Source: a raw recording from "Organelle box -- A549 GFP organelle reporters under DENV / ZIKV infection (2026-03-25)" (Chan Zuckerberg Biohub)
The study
Live A549 human lung adenocarcinoma cells, each well carrying one GFP-tagged organelle marker, were imaged in 3D every 6 h on a spinning-disk confocal, in two uninfected wells, a Dengue virus well and a Zika virus well.

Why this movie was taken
It is one of 9 fields filmed with this marker in the Dengue well (C2), part of a collection pairing organelle reporters with label-free images across conditions; nobody chose it for what it shows. Left panel: GFP-tagged H2BC21, a histone marking chromatin, as a maximum projection that may not span the cells' whole depth, gamma 0.7, brightest parts may saturate. Right panel: label-free phase of the same field, one plane, reconstructed from brightfield. There are 4 frames, at 0, 6, 12 and 18 h after the first; filming began a few hours after virus was added, dose not given. Scale 0.353 µm per pixel. No channel reports which cells are infected. Cells can move, divide or detach unseen between frames. Bleaching, drift and focus are uncorrected, and fields of one well may overlap.

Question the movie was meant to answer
In a Dengue-exposed well, what happens over 18 h, if anything, to the number, shape and chromatin appearance of nuclei and to the cells seen in phase?

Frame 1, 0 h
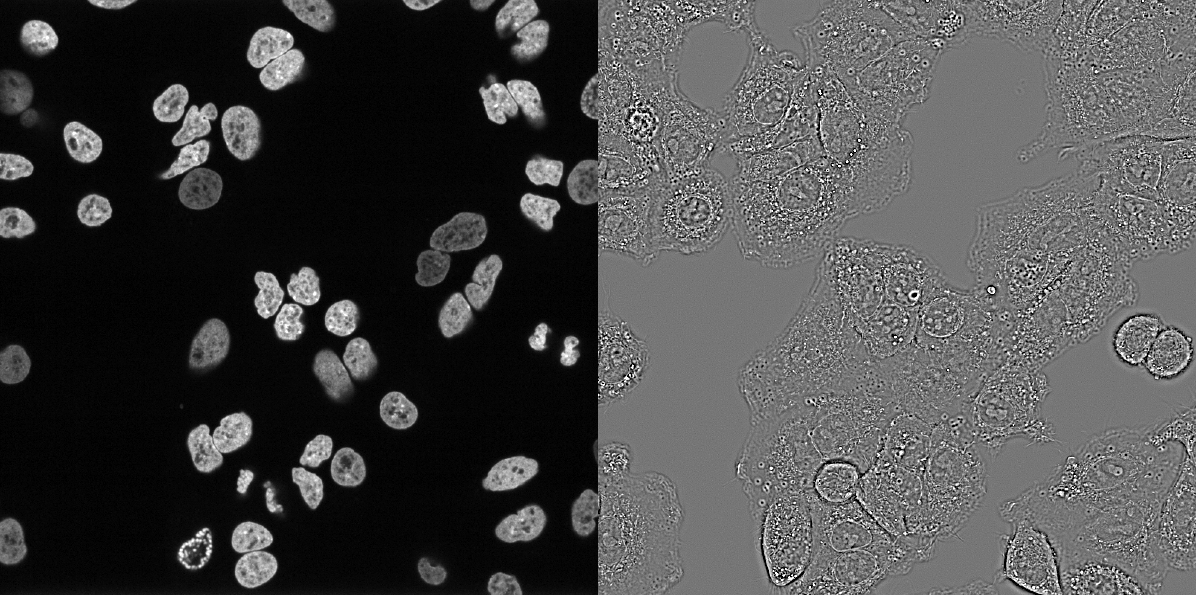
These A549 cells are epithelial-like and grow as flat, adherent islands, with almost a quarter of the field still bare substrate for spreading. H2BC21-GFP is built into nucleosomes, so it reports DNA packing: diffuse in interphase, compact in mitosis, with nucleoli appearing as chromatin-poor holes. Dengue is an RNA virus that replicates on ER membranes in the cytoplasm, but in other work its NS5 protein enters nuclei [PMC5004807] and its capsid binds core histones [PMC3164731]. Which cells are infected, if any, is unknown.

At this point, a few hours after virus addition, the population looks mostly healthy and is proliferating. Most of the nearly sixty nuclei are smooth ovals with fine chromatin texture and clear nucleoli. Two small, compact chromatin masses lie in a touching pair of rounded cells beside an island, which fits daughters in late mitosis; a second compact pair is probably another division. Several nuclei are lobed or indented, and one dim nucleus has a separate satellite about 6 µm across, probably a micronucleus from an earlier faulty mitosis, so odd shape this early is not evidence of infection.

One nucleus, near the lower edge, carries its chromatin as a beaded peripheral shell around a dark interior. This could be chromosome condensation at mitotic entry or early apoptosis.

Near the satellite-bearing nucleus, a coarse granular body about 11 µm wide has no matching compact chromatin. It may be a dying cell or debris on the sheet.

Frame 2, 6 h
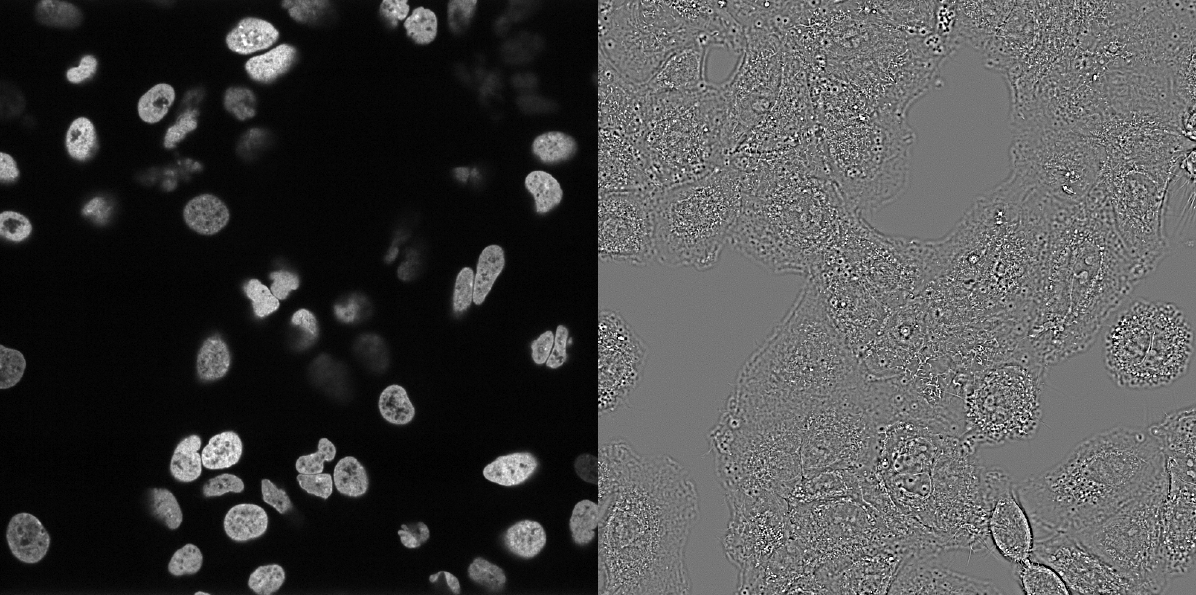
The A549 population is still completing divisions and spreading, with no clear virus-driven damage. The rounded pair beside the island has flattened into what looks like one granular disc, and its compact chromatin has reopened into two textured nuclei lying side by side, as expected in early G1; no cell border can be traced through the cytoplasm beyond the nuclei, so cleavage may not have held. The second compact pair has reopened too. Where the beaded nucleus was, two smooth nuclei now lie and no apoptotic fragments, which favours mitotic entry followed by division over apoptosis.

Near the lower edge, another cell has probably divided: its two daughters remain joined by a thin bridge, with small, incompletely expanded nuclei, consistent with late cytokinesis. Elsewhere, advancing cell margins have shrunk bare substrate from about 23% to 15% of the field.

Many central and upper nuclei look dim, blurred or cut into crescents, but the cells there remain spread, so they probably lie partly outside the imaged depth rather than having lost chromatin. Uninfected wells also blur at this time point, which supports that reading. The coarse granular body seen on the sheet at 0 h is no longer there, so it probably detached or drifted away.

One island-edge cell has become compact and granular around an intact nucleus. It may be retracting before mitosis or be transiently stressed.

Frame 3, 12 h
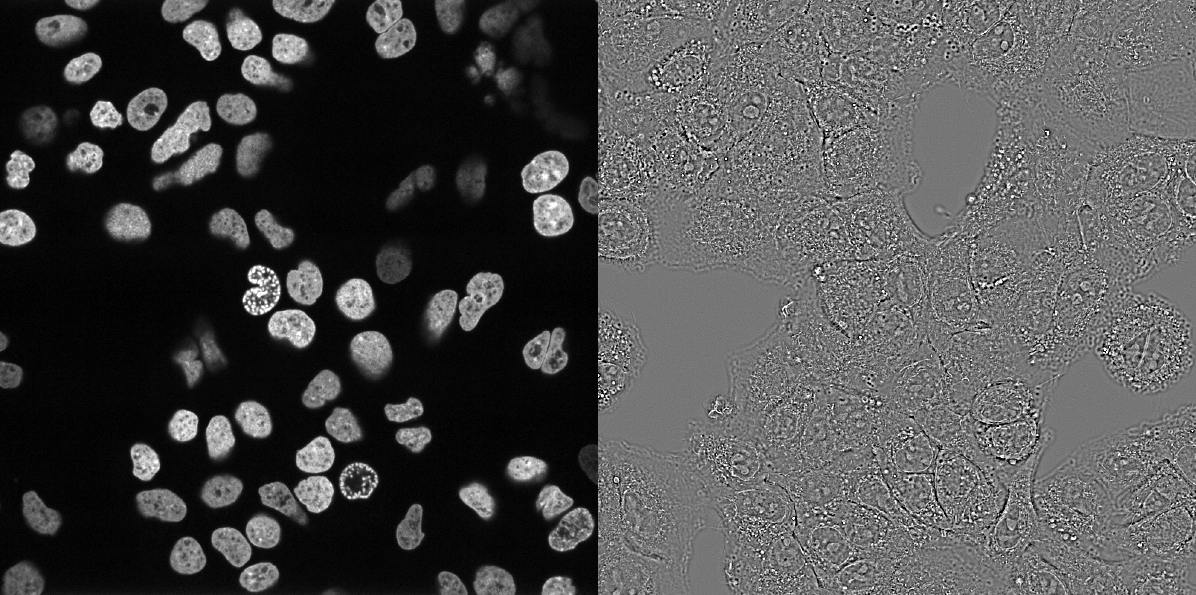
The population is still cycling and filling space 12 h into filming. Two nuclei, one kidney-shaped and one ringed around a chromatin-poor centre, have packed H2BC21 into bright beads within smooth outlines. This fits prophase, with chromosomes condensing against a probably still intact envelope, and resembles the 0 h nucleus that was apparently followed by two daughters. Both are large, about 190 and 160 µm² against a median near 120, as expected after DNA replication and unlike a shrinking apoptotic nucleus. A third nucleus near the field edge has coarse chromatin threads and may be entering prophase.

The compact, granular island-edge cell has been replaced by two abutting cells with a border between them and small, irregular nuclei, so it probably rounded up and divided. The bridged daughters have spread into the sheet.

Many central nuclei that were dim are sharp and evenly textured, supporting the depth explanation and inflating the higher nuclear count. Neighbouring cells have narrowed the upper gap and closed the small one beside it. The isolated granular cell keeps two apposed nuclei, perhaps because it is binucleate.

Near the top, one cell's chromatin is split into lobed masses and several separate round bodies, where only faint pieces showed at 6 h. The cytoplasm there stays spread, so micronuclei around a misshapen nucleus are at least as likely as apoptosis. There is no widespread death or chromatin change attributable to Dengue.

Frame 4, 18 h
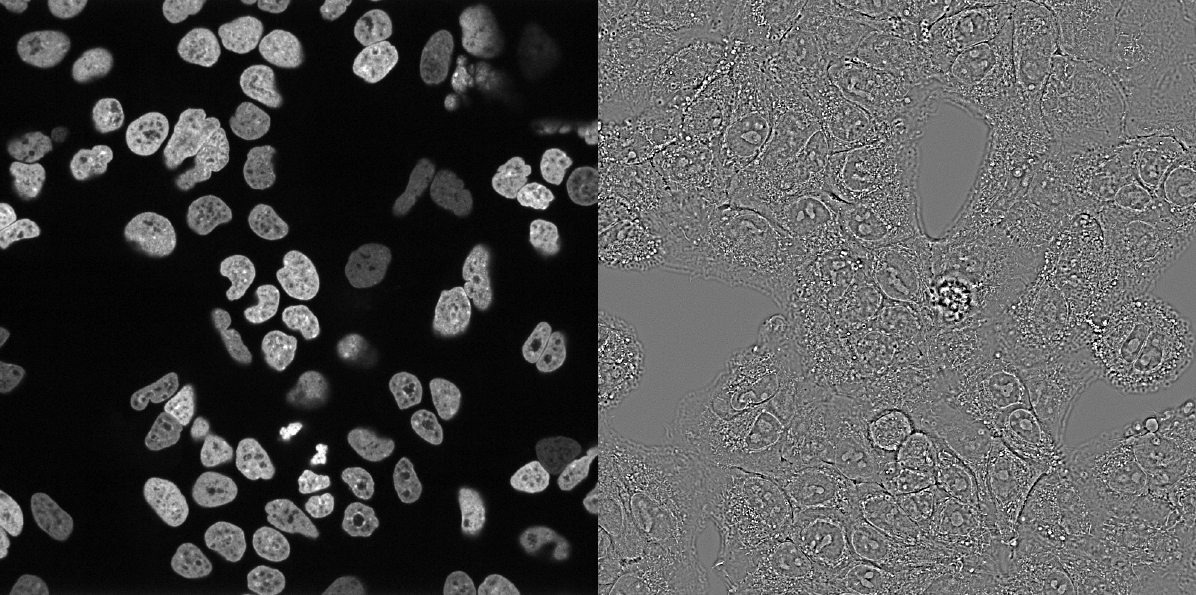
The A549 cells are still dividing at 18 h, and both beaded nuclei read as prophase appear to have completed mitosis. Two C-shaped nuclei lie where the kidney-shaped one was, and two smaller nuclei with clear nucleolar holes lie near the ringed one's position. Their chromatin has decondensed without visible fragmentation, which argues against early apoptosis, although 6 h gaps leave the lineages inferred. The thread-like nucleus at the field edge cannot be followed.

A new division is under way: two compact H2BC21 masses sit in adjoining rounded cells, as expected in telophase or cytokinesis. Just below lie two small nuclei, about 75 µm² each, probably newborn daughters. At 12 h this place held two neighbouring nuclei of equal size, about 140 µm², so both have probably divided within hours of each other, as sister cells sharing a cycle time often do.

One exception is a coarse granular body in phase, with no matching compact chromatin. It resembles the one present at 0 h, so it may again be a dying cell or debris on the sheet, and Dengue cannot be assigned as cause. The isolated cell still shows two enlarging nuclei and no border through its cytoplasm, strengthening the binucleate reading. The fragmented cluster persists inside a spread cell with an intact outline, which favours a living, micronucleated cell over a dying one. Cells continue closing gaps, leaving about 7% bare, and chromatin shows no population-wide change; sharper nucleoli may reflect focus.

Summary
A549 cells grow as an adherent sheet: they round up to divide, flatten again and spread into free substrate. H2BC21 follows the chromatin through that cycle. At 0 h, nearly sixty nuclei were visible, with two compact late-mitotic pairs, one beaded nucleus in a cell with a retracted, refractile margin, and a coarse granular body on the sheet that was gone by 6 h. By 6 h the beaded nucleus had apparently given two daughters, the mitotic pairs had reopened their chromatin, and another cell was probably finishing cytokinesis across a thin bridge. At 12 h, two large nuclei looked prophase-like, a third was perhaps starting, and a compact, granular cell had probably divided. By 18 h, daughter-like nuclei lay near both beaded positions, and two equal neighbours had probably divided close together, one pair of daughters still compact. Roughly ninety nuclei were then visible, with some of the change due to imaging depth and movement across the field edge. Bare substrate fell from about 23% to 7% of the field: a small upper hole closed by 12 h and a larger one shrank from about 2,800 to 600 µm². A second granular body at 18 h may be a dying cell or debris.

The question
The movie answers the descriptive part, but only partly. Nuclear number rises by roughly 60% between 0 and 18 h, most convincingly through the divisions at 0, 6 and 18 h; the 6 h and 12 h counts are distorted by dim, out-of-depth nuclei. One uninfected field, segmented in the same way, gained a similar fraction (27 to 45 objects, against 59 to 98 here), so no slowing of growth is evident. Interphase shape stays variable and chromatin keeps its fine texture and nucleolar holes, with no texture trend beyond the range in two uninfected fields; strong compaction occurs only in nuclei that fit mitosis. In phase, the sheet becomes more complete, without widespread rounding or detachment. Whether Dengue altered anything is not answered: infected cells are unmarked, each uninfected comparison is one field from another well at lower density, and subtle or later effects could be missed.

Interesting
1. The two rounded cells beside the island at 0 h look by 6 h like one granular disc with two apposed nuclei, and stay so to 18 h while both nuclei grow. The cleavage furrow may have regressed, making a binucleate cell, or the daughters may simply remain pressed together. Confidence is moderate. A membrane marker and 10-minute imaging would decide, with rates compared across wells.

2. Two neighbours of equal nuclear size at 12 h occupy the place where four daughter-like nuclei lie at 18 h, two already decondensed and two still compact. They may be sisters dividing nearly in step, or unrelated cells dividing by chance. Confidence is moderate for two divisions and low for kinship. Lineage tracking at 10-minute intervals would test it. No clear metaphase plate appears in this field, but uninfected cells and other Dengue-well fields show metaphase-like chromatin, so chance sampling of a brief stage is the simplest reading.

3. A cluster of lobed chromatin with separate round bodies near the upper edge is clear at 12 and 18 h and may already be present at 6 h. It sits inside a spread, intact cell, so micronuclei after faulty mitosis are likelier than death; overlapping nuclei remain possible. An uninfected field develops even more extensive clusters of this kind, and a satellite body already accompanies another nucleus at 0 h, so neither is specific to Dengue. Confidence is moderate. Full-depth stacks with lamin, cleaved caspase-3 and Dengue antigen would test this.

